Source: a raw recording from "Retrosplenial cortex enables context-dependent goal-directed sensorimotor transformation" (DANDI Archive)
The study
Thirsty head-fixed mice learn to lick for water within 1 s of a 3 ms deflection of one whisker, but only during one of two background noises, which alternate every 20 trials. Licking after a 10 ms tone is always rewarded. The authors ask how context changes the flow of cortical activity from sensation to movement.

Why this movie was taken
It is one of many recordings of the left dorsal cortex, imaged through the cleared skull in awake mice with a calcium indicator or a calcium-insensitive control protein. Here it is jRGECO1a (mouse line inferred): brighter means more neuronal population calcium. Single cells are not resolved. One dF/F panel, -3.7% (black) to +12.1% (white), minus each pixel's 25th percentile. Anterior right, lateral up, midline along the bottom; the top right corner is outside the brain. Clip 0 to 29.85 s, 200 frames, each averaging 15 raw frames (0.15 s), lightly smoothed; pixels 27.8 µm, picture enlarged 2x. Pink noise (whisker rewarded): whisker deflection 2.9 s, first lick about 3.3 s, water; no-stimulus trials 10.6 and 22.8 s, no lick response. Other movements are not listed. No laser is listed. Blood volume and movement also alter brightness; no haemodynamic, motion or bleaching correction was applied here.

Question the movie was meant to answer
Where and when does dorsal cortical activity change around whisker stimulation, licking and no-stimulus trials in this context?

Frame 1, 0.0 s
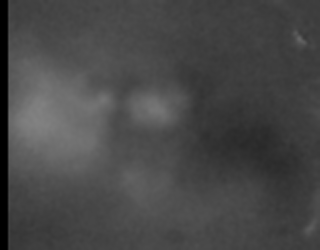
The system is the left dorsal cortex of an awake, thirsty mouse: visual areas at the back, somatosensory cortex further forward and lateral, motor and premotor areas in front. jRGECO1a reports calcium pooled from many neurons and their processes, so brightening mostly means more population spiking and synaptic drive, though uncorrected blood volume and movement also contribute. In earlier work, a whisker deflection travels through brainstem and thalamus to contralateral barrel cortex, then to secondary somatosensory and whisker motor cortex; frontal and tongue-jaw motor areas become active when the animal turns the sensation into licking. Here pink noise makes the whisker rewarded, and the clip will compare a hit trial with two no-stimulus trials.

No stimulus has arrived, yet the cortex is not uniformly quiet. A broad posterior territory, probably visual and neighbouring association cortex, sits a few per cent above its own low baseline, as does a smaller, separate patch in probable somatosensory cortex, perhaps barrel cortex. A medial patch is only weakly raised, and frontal, probably motor, cortex is at or slightly below baseline. This patchwork suggests ongoing activity, perhaps from spontaneous whisking, posture or arousal; one frame cannot separate these from slow haemodynamic change.

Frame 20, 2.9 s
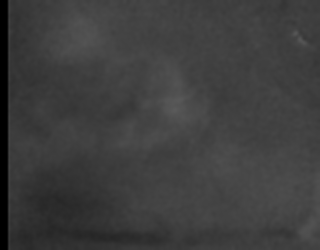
The cortex moves through a large spontaneous fluctuation before the whisker stimulus. The posterior activity retreats within about a second, while a broad territory from probable somatosensory into frontal motor cortex sinks below baseline. Near 0.9 s much of it is at or beyond the scale's lower limit, with a small patch in probable barrel cortex staying higher. By 1.5 s the trough has shrunk to separate somatosensory and motor pockets; at 2.0 s one central pocket remains while medial cortex is mildly raised. The posterior cortex then dips briefly at 2.4 s.

Regional changes this fast favour shifting population activity over slow blood-volume drift alone. Probably many neurons fell silent together, as occurs in quiet wakefulness, and then recovered, though haemodynamics and movement remain possible contributors.

At the nominal stimulus time the cortex is nearly even and close to baseline. The faint somatosensory patch is too weak to call a whisker response, and this frame may include little or no time after the deflection.

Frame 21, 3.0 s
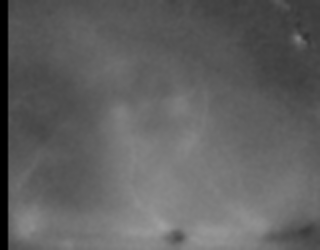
The cortex shows a brief touch response inside a much broader activation, roughly 0.1-0.25 s after the whisker deflection and before the first recorded lick. A compact focus where whisker S1 is expected climbs by nearly 4%, about 1% more than its surroundings and a larger local step than any before it. A second small peak lies more anteriorly and medially. Earlier work found focal responses in primary and secondary whisker somatosensory cortex after a whisker deflection, before activity spread frontally [PMC8285666], so the whisker S1 focus is probably sensory input.

Population calcium also rises by roughly 4-5% across medial cortex, from the midline into central, probable sensorimotor territory and forward toward motor areas. Lateral frontal cortex rises by about 2% and posterior, probably visual, cortex by about 1%. The strong medial rise exceeds a touch response; probably preparation to lick, a whisker or body movement, or a surge of arousal adds to it. Blood-volume responses usually build more slowly, but midline and frontal signals also appear in calcium-insensitive mice [PMC8285666], and sharper vessel lines and paired bright-dark edges suggest slight brain motion, so the midline rise is the least secure part.

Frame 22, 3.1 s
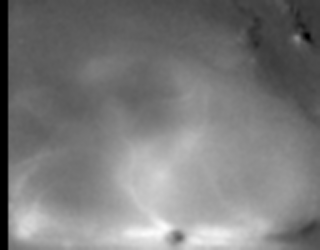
The cortex moves from a broad rise with a touch focus to a stronger, uneven activation, just before the recorded first lick. Population calcium reaches roughly 7-9% above baseline in medial central cortex, probably limb and trunk sensorimotor areas, and appears higher still along the midline. Frontal, probably motor, cortex rises to about 5-6%, and posterior cortex more weakly, to about 3%. A lateral central pocket beside and partly including whisker S1 hardly changes, and the S1 focus loses its lead over its surroundings. The touch response was therefore brief, while a small posterolateral patch near secondary somatosensory and auditory cortex starts to stand out.

The medial and frontal weighting fits a mouse preparing or beginning to move. Probably motor commands, body-movement feedback and arousal now outweigh the touch input, although a hit alone cannot separate the decision to lick from other movement. The pocket could reflect local inhibition or simply weaker drive. The brightest midline and vessel-like streaks may owe much of their brightness to brain motion or blood volume, since the midline also brightens in a calcium-insensitive control mouse.

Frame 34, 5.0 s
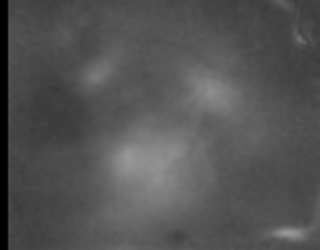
The cortex reaches its strongest activation as licking begins, then settles into separate islands. Around the first lick and through 3.8 s, frontal, probably motor, cortex climbs to about 7%. The medial sensorimotor area, probably limb and trunk, reaches nearly 12%, and a new anterolateral focus, probably tongue-jaw sensory cortex, reaches about 9%. Their timing fits licking commands, mouth and body feedback and possibly water delivery, which this trial cannot separate. The pocket between them, which takes in whisker S1, sinks back to about 2%, so the drive is regionally selective and does not sustain the touch response.

The decline starts by 4.1 s and quickens between 4.3 and 4.7 s, when frontal cortex falls to about 2-3%. The midline, vessel lines and non-brain edges change at the same time, so part of the broad signal was probably brain motion or blood volume. At 5.0 s the two foci persist at about 4-5%, along with the posterolateral patch, probably near secondary somatosensory or auditory cortex, which has stayed active since before the lick and peaked at about 5% at 4.5 s. Probably continued movement and its sensory feedback sustain them after the frontal drive wanes, together with the indicator's slow decay.

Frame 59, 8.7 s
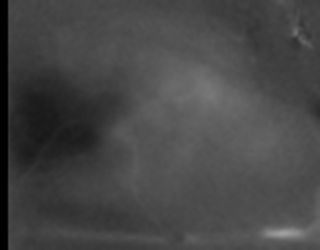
The cortex passes from lick-related activation into shifting activity between trials. The medial sensorimotor focus, probably limb and trunk, fades to about 1% by 5.7 s, while probable tongue-jaw cortex fades to about 2% and stays distinct. Tongue-jaw cortex then strengthens again, to about 5% near 7.1 s, and is still 4-5% up at 8.4 s. Later licking or swallowing could drive this second rise; only the first lick is listed.

Visual cortex rises to about 3% at 5.4 s, falls back, then joins a broad posterior and central activation that peaks at about 6% by 7.4 s. That territory reaches whisker S1 and curves around a low somatosensory pocket, which shrinks and largely fills in by 8.1 s. A bright posteromedial spot at 5.6-6.2 s is a weak guide to retrosplenial activity, because a similar spot brightens in a calcium-insensitive control mouse. Between 8.1 and 8.7 s, probable visual cortex drops to about 2-3% below baseline while frontal and lateral sensorimotor cortex remain mildly raised. So regional and fast a drop suggests that local neurons fell quiet together, rather than uniform bleaching. Vessel outlines show that blood volume or motion also contributes, and arousal or movement could drive either signal.

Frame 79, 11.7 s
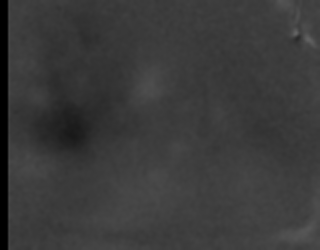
The cortex settles from patchy spontaneous activity to near baseline and shows no hit-like surge around the no-stimulus trial at 10.6 s. At 9.2 s several small foci, about 2-3% up, line probable somatosensory cortex while visual cortex is still depressed. By 9.8 s visual cortex has recovered and most foci are fading; a weak anterolateral patch, perhaps tongue-jaw cortex, persists at 10.2 s.

At 10.7 s activity is nearly even. By 11.3 s a compact, rounded part of probable visual cortex falls to about 3% below baseline while central sensorimotor cortex rises by 1-2%; by 11.7 s the trough has shrunk and the central rise is gone. A similar visual trough came at 8.7-9.2 s without a listed trial, so this one is probably spontaneous, a brief shared silence of local neurons, rather than a response to the trial. Absence of a medial-frontal surge here fits that activity being tied to whisker input, licking or movement, though one trial cannot separate these.

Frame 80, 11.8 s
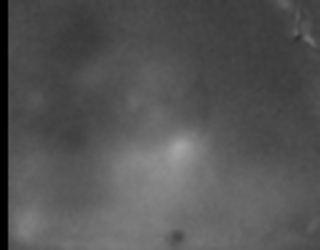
The cortex abruptly launches a medial activation with no listed stimulus, about 1.2 s after the no-stimulus trial began. Within one 0.15 s step, population calcium climbs from near baseline to about 4% across central-medial, probably limb and trunk sensorimotor, cortex, and to about 6% in a compact focus at its anterolateral edge, perhaps a limb representation. A weaker rise follows the midline into medial frontal cortex, and the visual trough refills. A posteromedial spot also brightens, but a similar spot varies in a calcium-insensitive control mouse, so it is not safe evidence of retrosplenial activity.

Lateral frontal and probable tongue-jaw cortex rise by only about 1%, so this looks less like licking than a spontaneous limb or body movement, or a burst of arousal. The speed and compact focus favour neuronal calcium over slow blood-volume change, though motion may add to the broad rise.

The medial start resembles the hit at 3.0 s, so that component does not require whisker deflection, which strengthens the movement or arousal explanation offered then. The hit's whisker S1 focus has no counterpart here, which supports a separate touch component.

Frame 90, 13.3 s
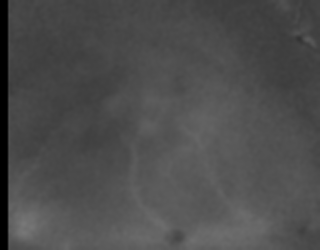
The medial burst proves brief and contracts into the limb-trunk area. By 12.2 s the broad rise along the midline and into frontal cortex is gone, while a compact block of probable limb-trunk cortex stays about 3% up, with its strongest activity along the lateral edge. It fades to near baseline by 12.6 s. The confined remnant probably reflects local neurons driven by limb or body feedback, prolonged by indicator decay; the broad part was probably arousal or motion.

The visual trough does not return. Instead a separate, more lateral trough, probably in auditory cortex, falls about 1% below baseline at 12.2-12.4 s and is gone by 12.6 s, while two small visual patches brighten briefly. Brief local quiet can therefore end in one posterior area as it begins in another.

From 12.9 s branching vessels stand out over medial cortex, about a second after the burst, consistent with a delayed blood-volume or oxygenation response, though motion could do the same. The posteromedial spot brightens with them, to about 3% by 13.3 s, which fits a shared vascular or motion source. By then central and frontal cortex sit only 1-2% up. Nothing here resembles the sustained tongue-jaw activation of the hit.

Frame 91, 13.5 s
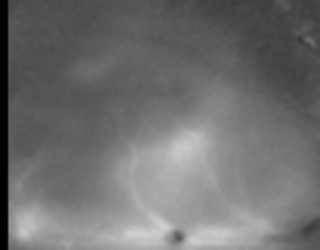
The cortex launches a second, stronger medial burst, about 1.7 s after the first and nearly 3 s after the no-stimulus trial began, again with no listed stimulus. Within one 0.15 s step, probable limb-trunk sensorimotor cortex climbs from about 2% to 6%. A compact focus at its anterolateral edge reaches about 8%, much as at 11.8 s. That repeat suggests the same local population, perhaps a limb representation, is recruited during repeated bouts of movement.

Medial frontal, probably motor, cortex rises to about 5%, and lateral frontal cortex to about 4%, so frontal recruitment is wider than in the first burst. Most visual cortex gains only about 1-2%, and a faint posterolateral patch appears, probably near secondary somatosensory or auditory cortex. With no distinct tongue-jaw focus, body movement or arousal is likelier than licking. The sharper midline, vessel lines, posteromedial spot and shifted dark anterior edge suggest that brain motion or blood volume adds to the broad rise, but this explains the compact focus less well.

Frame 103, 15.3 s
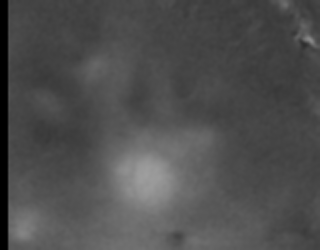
The second burst grows into a hit-like activation of medial and frontal cortex, then contracts into one limb-trunk area. By 13.8 s frontal, probably motor, cortex reaches about 5-6%. The saturated midline, bright posteromedial spot, sharp vessels and dark anterolateral margin point to added brain motion or blood volume. At 14.1 s a patch lateral to the limb focus, probably tongue-jaw or face cortex, stands out briefly at about 6% beside a low somatosensory pocket, so mouth movement is less easily excluded than I suggested at 13.5 s.

As frontal cortex falls toward baseline, the limb-trunk block strengthens again, to about 9% by 14.3-14.4 s. Its peak then shifts posteromedially, leaving a rounded focus at about 6% by 15.3 s. In mouse somatosensory maps, hindlimb lies posteromedial to forelimb, so this may be a handover between body-part populations, or slower decay where drive was strongest. Growth during the frontal decline favours continuing movement feedback over indicator decay alone.

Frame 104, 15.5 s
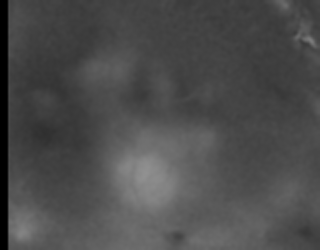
The cortex continues to wind down from the second burst, while weak activity reappears outside the limb-trunk area. The rounded focus in probable hindlimb-trunk cortex slips from about 6% to 5% without moving further. A gradual loss in place is what falling spiking plus slow indicator decay would give, so the handover I suggested at 15.3 s gains no new support.

Meanwhile a small patch of medial frontal cortex, probably secondary or whisker motor cortex, rises by about 1% to near 2%, and the posterolateral patch, probably near secondary somatosensory or auditory cortex, spreads forward at a similar level. In earlier work, whisker sensory and motor areas are reciprocally connected and often active together, so a little whisking is one guess. Both changes are small, and a spot beside the frontal patch darkens, so slight motion or blood-volume change could contribute. Lateral frontal cortex remains near baseline, giving no sign of hit-like licking activity.

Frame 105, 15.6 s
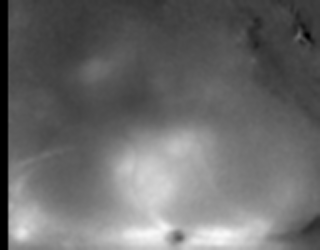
The cortex launches a third unprompted medial burst, about 2.1 s after the second, cutting short the decline of its limb-trunk activity. Within one 0.15 s step, population calcium in the rounded, probable hindlimb-trunk focus rebounds from about 5% to 9%. A separate focus at the anterolateral edge of this block climbs from about 3% to 8%, near the earlier compact focus. Two foci active together suggest that a new bout of movement recruits several body-part populations, perhaps hindlimb and forelimb, rather than handing activity from one to the other.

Medial frontal, probably motor, cortex rises to about 5%, and lateral frontal cortex gains about 2-3%, reaching 3-3.5%, but no tongue-jaw focus appears in this step. The posterolateral patch, probably near secondary somatosensory or auditory cortex, contracts yet brightens from about 2% to 3%, so whisker movement alongside the body movement remains possible. The near-saturated midline, bright posteromedial spot, vessel streaks and newly dark anterior margin again suggest that brain motion or blood volume inflates the broad rise.

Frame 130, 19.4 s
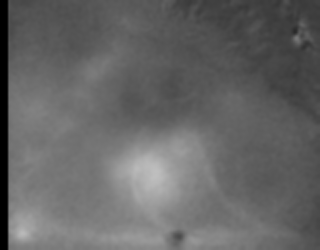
The cortex keeps its limb-trunk area active through a fourth unprompted burst, in a series now running at about 2 s intervals. At 15.9 s a small tongue-jaw patch joins the third burst; by 16.2 s the midline and frontal surge collapses and a probable somatosensory pocket sinks below baseline, yet the limb-trunk block stays well raised. The broad surge rebuilds from 17.6 s and peaks at 17.9 s, when the block reaches the scale's upper limit, about 12%. A posterolateral patch near secondary somatosensory or auditory cortex and, by 18.0 s, probable tongue-jaw cortex at about 7% also stand out, so face movement is possible. That surge also fades by 18.8 s, and brain motion or blood volume probably inflated it.

Within the block, the two foci rise together and then separate: the anterolateral one, perhaps forelimb, leads at 16.8 and 18.8 s, and the posteromedial one, perhaps hindlimb-trunk, dominates at 17.4 and 19.4 s. Its brightening at 17.4 s cannot be slow decay alone, so I dismissed a handover too quickly at 15.6 s; repeated stepping or postural adjustment is one guess. Curved vessels bordering the block suggest that blood volume or motion contributes too.

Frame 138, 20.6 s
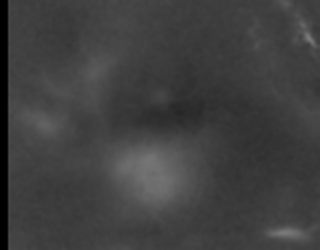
The cortex leaves its long active bout, with no fifth burst at the expected time near 20 s. After a brief dip at 19.5 s, the limb-trunk block rebounds to about 8% at 19.8 s, probably from a last bout of movement. It then shrinks to a rounded, probable hindlimb-trunk focus at about 3% by 20.6 s, and the anterolateral focus disappears. This gradual loss fits waning spiking plus slow indicator decay.

The midline line, border vessels and posteromedial spot instead fade abruptly around 20.1 s, and a new streak then appears at the frontal midline. Probably the brain shifted back as posture relaxed; their joint disappearance supports a motion or vascular origin for that spot. The block outlasts the shift, supporting a neuronal origin.

Probable visual cortex falls in a compact, rounded trough at 19.8 s, refills by 20.4 s and overshoots slightly, as near 12 s. This repeat suggests a brief shared silence and rebound. The somatosensory pocket sinks about 1% below baseline.

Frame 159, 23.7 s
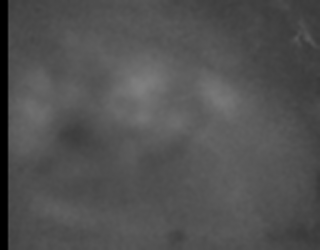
The cortex drops from its active bout into a quiet-wakefulness-like state, then reactivates laterally. The probable hindlimb-trunk focus is gone by 21.0 s, a quicker end than the gradual waning I described. A brief medial trough follows, then at 21.6 s population calcium falls to about 3% below baseline, from probable somatosensory into frontal cortex, while probable visual cortex rises to about 2-3%. The same opposition appeared near 0.6 s, so shared silence of sensorimotor neurons recurs; here it follows the end of a probable movement bout. By 22.2 s the trough has shrunk to an anterolateral pocket, which dips again at 22.6 s before activity becomes nearly even by about 22.9 s.

Around the no-stimulus trial at 22.8 s, no abrupt medial-frontal surge appears. Instead, cortex rises gradually to about 2% by 23.7 s, with peaks near 4% in probable barrel cortex and close to that last silent pocket, perhaps tongue-jaw or face cortex. Rebound or whisker and face movement could drive this; slow blood-volume change may add to the broad part. A small, round visual trough also returns.

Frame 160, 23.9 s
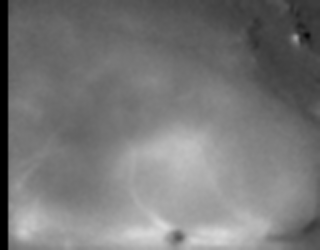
The cortex launches another abrupt medial burst with no listed stimulus, about 1.1 s after the no-stimulus trial began. Within one 0.15 s step, population calcium in probable limb-trunk sensorimotor cortex climbs from about 1% to 6-8%, strongest along its lateral and anterolateral edge, as in earlier bursts. Medial frontal, probably motor, cortex reaches about 6%, and lateral frontal cortex about 4-5%. Probable barrel cortex gains about 1% and tongue-jaw cortex about 2%, so their earlier peaks blend into the general rise. Whisker or face movement may have come first, with body movement or arousal now joining in.

The 11.8 s burst had a similar delay after its trial, but two cases, and several bursts far from any trial, make a trial-locked response only a guess.

The bright midline and posteromedial spot, curved vessel, dark anterior margin and paired bright-dark spot outside the brain indicate that brain motion or blood volume inflates the rise. The visual trough all but fills in, so its local silence has probably ended or is masked by this rise.

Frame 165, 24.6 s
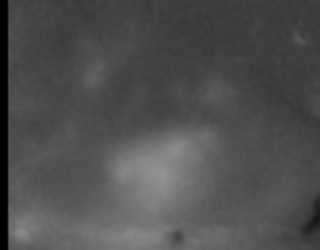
The burst peaks within 0.15 s and then contracts into its limb-trunk core, with two small lateral patches outlasting the broad wave. At 24.0 s population calcium reaches nearly 12% at the block's anterolateral edge and about 6-7% in frontal, probably motor, cortex. A compact anterolateral focus, probably tongue-jaw or face cortex, also jumps to about 8%, so this area joins at the peak even though no lick response is listed. Between 24.3 and 24.4 s frontal cortex falls to about 2% while the block still holds about 5-7%. The midline, vessels and dark anterior margin fade over the same steps, so brain motion or blood volume probably inflated the broad part.

Strength shifts posteromedially by 24.3 s, then is shared by both foci as the block sinks to about 5%. Such switching suggests that probable forelimb and hindlimb-trunk populations decay or receive movement feedback differently.

The tongue-jaw focus falls to about 2-3% by 24.4 s and then fades, while a posterolateral patch, probably near secondary somatosensory or auditory cortex, stays about 2% up beyond the low somatosensory pocket. Face or whisker movement probably recruits them, so tongue-jaw cortex did more than blend into the general rise, as I said at 23.9 s.

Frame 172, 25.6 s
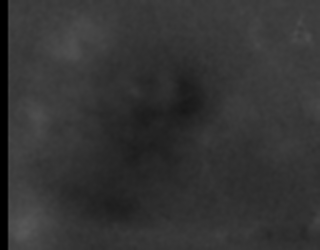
The cortex repeats the sequence that ended its long active bout: limb-trunk activity collapses, the brain settles back, and sensorimotor cortex falls quiet. Population calcium in the probable limb-trunk block drops from about 5% to 2% by 24.9 s, its anterolateral focus fading before the posteromedial part, and is near baseline by 25.2 s. The dark anterior margin then vanishes and a frontal-midline streak appears, as after 20.1 s, so posture probably relaxed again.

Somatosensory cortex stays briefly active. Two neighbouring foci, perhaps within barrel cortex, reach about 2% at 25.4 s beside the weaker anterolateral patch, while a visual patch also rises. Whisking or spontaneous cortical activity could drive them.

By 25.6 s this region has sunk into a trough about 2% below baseline between the former foci, with a weaker arm reaching posteromedially. Loss this quick suggests shared silence as movement stops, as near 21.6 s, though shallower and with little frontal involvement. Slow blood-volume change alone fits poorly.

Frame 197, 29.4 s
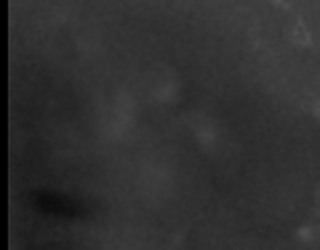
With no body-movement burst under way, the cortex swings between local silence and local activity, as in drowsy or quiet wakefulness. Probable visual cortex falls from 25.8 s and by 26.3 s lies at or beyond the scale's lower limit, with troughs reaching through somatosensory to lateral frontal cortex. It refills to about 2% by 26.9 s. Here visual cortex falls silent most deeply, so the opposition to sensorimotor cortex I described at 21.6 s is not fixed.

Probable anterior barrel or adjoining face cortex then alternates. A compact focus jumps to about 4% at 26.6 s while visual cortex is still silent, and is present again at about 3% at 26.9 s. The same site is a trough at 27.6 s, and at 28.2 s a focus of about 3% appears just behind a remaining trough. By 28.8 s an anterior-posterior band of somatosensory cortex is 4-5% up while central-medial cortex stays low. Nearby neurons probably pause and rebound together; whisking could add to the peaks, but slow blood-volume change fits poorly.

By 29.4 s three weak foci remain, and a compact posteromedial trough, probably medial visual cortex, lies about 3% below baseline.

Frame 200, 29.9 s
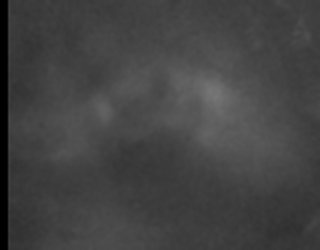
The cortex ends the clip by rebounding from local silence into a lateral, forward-moving activation, with no listed stimulus. Probable medial visual cortex refills mostly within one 0.15 s step after 29.4 s, while the weak somatosensory foci regroup. By 29.7 s an arc of probable barrel and neighbouring somatosensory cortex reaches about 2%. By 29.9 s its centre has faded, and an anterolateral focus that appeared at 29.7 s strengthens to about 3-4%, with weaker activity spreading toward frontal motor cortex. A compact focus of about 2% also emerges close to the expected whisker S1 site.

This order suggests that somatosensory activity recruits more anterior areas, as connected sensory and motor cortex often do in quiet wakefulness; whisking or face movement could also drive it. If the anterior focus is tongue-jaw cortex, mouth movement is possible, but the rise is far below the hit's. Central-medial, probably limb-trunk, cortex stays low and the midline does not flare, so this differs from the earlier bursts and owes less to brain motion.

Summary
Mouse dorsal cortex combines touch input, motor commands, movement feedback and arousal; jRGECO1a reports the pooled calcium. Before the stimulus, visual and sensorimotor territories fluctuate, with sensorimotor silence near 0.9 s. At 3.0 s, just after whisker deflection, a brief focus stands out at whisker S1 while medial cortex rises broadly. Around the first lick and through 3.8 s, frontal cortex reaches about 7%, probable tongue-jaw cortex about 9% and limb-trunk cortex nearly 12%. Frontal activity falls to 2-3% by 4.7 s and limb-trunk to about 1% by 5.7 s; tongue-jaw stays distinct and rises again to about 5% near 7.1 s.

Visual and central cortex peak at about 6% near 7.4 s, then cortex drifts between patchy states, such as the visual trough at 8.7 s. Without listed stimuli, abrupt medial bursts start at 11.8, 13.5 and 15.6 s, with another surge peaking at 17.9 s; between the later surges a limb-trunk core persists (15.3 s). This activity ends by 21.0 s, and sensorimotor silence follows at 21.6 s. Another burst at 23.9 s is over by 25.2 s. Local troughs and rebounds then dominate, ending with lateral somatosensory and anterolateral activity at 29.9 s. Body movement or arousal probably drives the bursts.

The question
Partly answered. After whisker deflection, a brief whisker S1 focus and a broad medial rise appear in the same 0.15 s frame (3.0 s, before the recorded lick), so their order is not resolved. Frontal cortex strengthens next (3.1 s), followed by a distinct tongue-jaw focus around licking. The S1 focus exceeds its surroundings by only about 1% and is lost in the next frame; the first frames of the unprompted bursts lack it. The no-stimulus trials at 10.6 and 22.8 s show no immediate surge (10.7 s; gradual rise to 23.7 s), but bursts follow 1.1-1.2 s later. Similar medial bursts occur far from any trial, so the hit's medial rise cannot be assigned to touch or the lick decision. The midline and a posteromedial spot also brighten in a calcium-insensitive control mouse, so they cannot be read as neuronal alone. One hit, one context, unlisted movements, brain motion and uncorrected haemodynamics prevent a test of context.

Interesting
1. The limb-trunk area keeps two foci that rise together, then alternate in strength (15.3-19.4 s), with surges about 2 s apart. Forelimb and hindlimb-trunk populations may be engaged in repeated stepping or postural shifts. Confidence is moderate for the foci, low for their identity. Paw video and somatotopic mapping in the same mouse would test it.

2. Compact visual troughs recur (8.7, 11.3, 19.8, 23.7 s), some refilling within about a second. They could be local shared silences, resembling quiet-wakefulness off periods. One calcium-insensitive control clip from another mouse shows no such compact cortical troughs. Confidence is moderate that they are regional, low on mechanism. Visual-cortex electrodes with pupil tracking, plus more controls matched for movement, would separate silence from haemodynamics.

3. After the hit, probable tongue-jaw activity stays distinct as limb-trunk activity ends (5.7 s), then rises again (7.1-8.4 s). Later licking or swallowing may drive it, separately from a whole-body response. Confidence is low from one trial. Aligning many hits to every lick and jaw movement, with reward omitted on some trials, would test this.

